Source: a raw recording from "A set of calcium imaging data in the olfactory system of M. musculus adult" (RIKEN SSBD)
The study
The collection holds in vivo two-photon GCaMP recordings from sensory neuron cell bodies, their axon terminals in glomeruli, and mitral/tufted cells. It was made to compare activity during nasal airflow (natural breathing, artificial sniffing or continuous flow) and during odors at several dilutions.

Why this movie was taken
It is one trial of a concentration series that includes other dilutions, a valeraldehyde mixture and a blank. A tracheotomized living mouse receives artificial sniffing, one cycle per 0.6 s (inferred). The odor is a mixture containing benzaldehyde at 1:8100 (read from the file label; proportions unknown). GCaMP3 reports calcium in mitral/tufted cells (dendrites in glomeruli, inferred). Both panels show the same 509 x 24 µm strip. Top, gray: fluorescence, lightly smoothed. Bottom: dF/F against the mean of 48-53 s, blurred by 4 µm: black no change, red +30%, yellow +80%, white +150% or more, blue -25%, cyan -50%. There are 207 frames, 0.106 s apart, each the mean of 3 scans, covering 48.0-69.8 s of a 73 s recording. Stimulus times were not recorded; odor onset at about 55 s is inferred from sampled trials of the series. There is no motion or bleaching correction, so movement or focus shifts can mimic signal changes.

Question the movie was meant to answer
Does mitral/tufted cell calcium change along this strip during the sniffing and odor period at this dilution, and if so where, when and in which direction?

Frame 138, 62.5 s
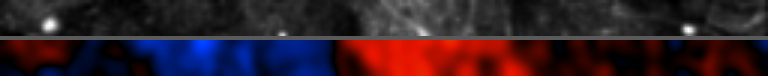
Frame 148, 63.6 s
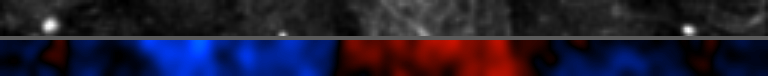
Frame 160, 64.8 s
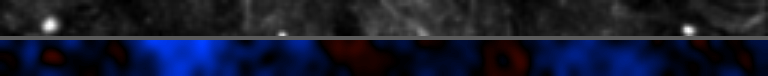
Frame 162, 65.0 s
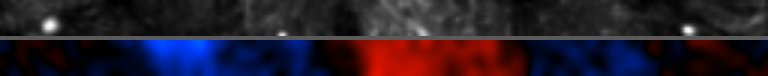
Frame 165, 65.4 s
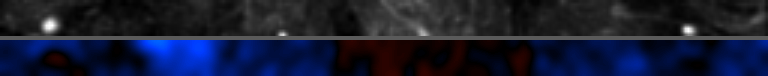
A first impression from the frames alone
The most excited glomerular domain falls to a flat floor below baseline and loses its sniff rhythm for over 7 s. Seen: after peaks near 140%, this domain crosses baseline at about 62.2 s and holds about 17-20% below it to the end, filling the same oblique outline that was excited. It stays flat while its neighbours resume swinging. A constant floor with no rhythm looks more like loss of ongoing input than added phasic inhibition. The notes report a similar floor at 1:300 and 1:100. Inference: tonic and sniff-driven calcium may supply roughly a fifth of resting fluorescence here, and the floor may be what remains when sensory axons fall silent through adaptation, depolarization block or presynaptic inhibition. A non-neural alternative is a slow GCaMP loss that scales with activity (acidification, local blood volume, bleaching of the calcium-bound form). That would lower the level but should not by itself erase the rhythm.

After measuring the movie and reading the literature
Strongly smelled glomerulus falls silent, losing its sniff rhythm
In one mouse, after each of four odor trials but not a blank, one spot in the smell center dropped to a steady level below rest and stopped pulsing with each sniff for at least six seconds while some neighbours kept pulsing; a temporary loss of nerve input could explain it, but input was not measured.

The cause could not be tested: these files contain mitral/tufted calcium only, with no axon or glutamate signal, reference channel or drug. The likely source paper was unavailable and may already plot these traces.

What is seen is firm but narrow. In one outer domain of one mouse, fluorescence falls below rest and the sniff rhythm disappears in 4 of 4 odor trials and 0 of 1 blank. In the 1:8100 trial it peaks at +140%, crosses baseline at 62.1 s and stays near -20% to the end. Sniff-frequency amplitude drops from 0.048 to 0.004; control windows never fall below 0.029. The gray panel alone agrees, and an injected rhythm of 0.010 is recovered, so anything left is under about 10-15% of normal. Mid keeps its rhythm in the same frames, so frame averaging or failed sniffing cannot explain the loss. The detector offset makes -20% a lower bound (about -45% above display black).

The effect is not a rule for strong excitation. Mid, with peaks up to 1.43, is never silent (0 of 4 trials); right is silent only once, for 0.9 s. Inner is silent longest at the two highest doses, where its own peak is smallest. Depth does not follow excitation, which argues against bleaching or acidification.

The best inference is temporary loss of excitatory drive (about 65%), perhaps sensory neuron adaptation or depolarization block (about 50%). Supporting this, outer minima are similar in all four odor trials (-0.185 to -0.217), collapse comes earlier at higher benzaldehyde doses, and at 1:300 equal levels carry very different rhythm (0.003 and 0.040). Literature gives plausible pieces: resting glomerular calcium depends partly on sensory firing and airflow, and habituation can be peripheral.

Several results go against it. Inner floors vary with trial (-0.134 to -0.185). In the valeraldehyde trial the outer level partly recovers without clear rhythm. At 1:300 the rhythm returns nearly in antiphase in both outer and inner, though inner returns in phase at 1:8100 and Val. Circuit inhibition (about 25%) could account for these and for spared neighbours. GCaMP3 insensitivity at low calcium probably contributes.

So the observation is confirmed; the reader's step from flatness to lost input is only partly supported. The nearest paper opened, PMC8059884, links M/T suppression to reduced glutamate but scores it only to 500 ms after odor, and finds it very rare in glomeruli with excitatory glutamate signals. What is left as new is the long joint loss of tone and sniff rhythm in one domain.

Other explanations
1. Circuit (postsynaptic or lateral) inhibition, about 25%. For: spares other strongly excited domains, fits near-antiphase recovery at 1:300, and sensitive glomeruli that fall with dose are modelled this way (PMC11908152). Against: must erase the rhythm for 6-12 s. Flatness does not exclude it.

2. Presynaptic GABA-B/D2 inhibition of terminals, about 15% (counted in loss of drive). For: would lower both tone and rhythm. Against: usually partial and short (established knowledge). Untested.

3. Calcium below GCaMP3's sensitive range hides an intact rhythm, about 6% alone, likely as a contributor. For: low level and flatness are not independent. Against: equal-level epochs at 1:300 with tenfold different rhythm, though one is during odor and decay, the other during recovery. It cannot be excluded at -0.2, where no rhythmic epoch exists.

4. Indicator loss scaled with activity (acidification, bleaching), about 2%. Against: inner 1:100 has 0.35 s integrated excitation and -0.185; mid 1:100 has 8.3 s and no undershoot.

5. Blood volume, movement or focus, about 2%. For: shifts at 1:100 reach 1-1.7 display px, at 1:300 and Val up to 0.9. Against: 0.35 px or less in the main movie, landmarks within about 2%, glomerular outline.

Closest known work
Nearest, opened in part: PMC8059884, glutamate and calcium imaging of M/T glomeruli. Same: suppression often goes with glutamate below baseline, which the authors say could reflect OSN adaptation, receptor-level inhibition or less ET drive; higher dose gives more adaptation and weaker inhalation coupling. Differs: suppression scored only to 500 ms after odor offset. Against my reading: there, M/T suppression was very rare in glomeruli with excitatory glutamate signals (2 of 72 in anesthetized mice).
What is left as new: a floor of at least 6 s, similar across four stimuli, with loss of the sniff rhythm, in one domain of one mouse.

Others opened in part: PMC13116878: resting glomerular calcium depends on spontaneous and airflow-driven OSN firing, but also on cholinergic input; no post-odor silence. PMC4585128: M/T glomerular habituation after 30 s odor is peripheral; measures test odors, not baseline or rhythm. PMC11908152: sensitive glomeruli lose output at high dose; explained by inhibition. PMC6045664: Ano2 and depolarization block limit OSN spiking; axon responses only. PMC8369031: adaptation review. PMC8474650: input/output adaptation, with varied off responses and suppression in M/T glomeruli (62 of 500 complex). PMC3610170, PMC8275716: sniff-coupled fluorescence in clean air; M/T inhibition.

Not opened: Lecoq 2009 (peripheral adaptation at high concentration), citation only.

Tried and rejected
Could processing make it? Frames average 3 scans over 0.106 s (about 6 samples per 0.6 s sniff), so averaging cannot erase a 1.67 Hz rhythm, and neighbours in the same frames keep it. The 4 µm blur is small against a domain about 50 µm wide. The color map is not the cause: the gray panel alone shows the loss and injected rhythms are recovered; injection was after 8-bit display, so it does not test the raw detector. Retained offset shrinks dF/F but does not flatten it selectively. A single optical plane cannot show whether other depths are silent. The excerpt ends at 69.8 s of 73, so recovery is cut off.

Rejected: rhythm merely scaled by lower fluorescence; activity-scaled loss; duplicates or saturation; failed sniffing (mid keeps rhythm).
Withdrawn from my first draft: that strongly excited glomeruli in general fall silent, that one floor holds at every dose in both domains, and that level and rhythm always recover together.
Not used: absolute gray floors across trials (focus differs).

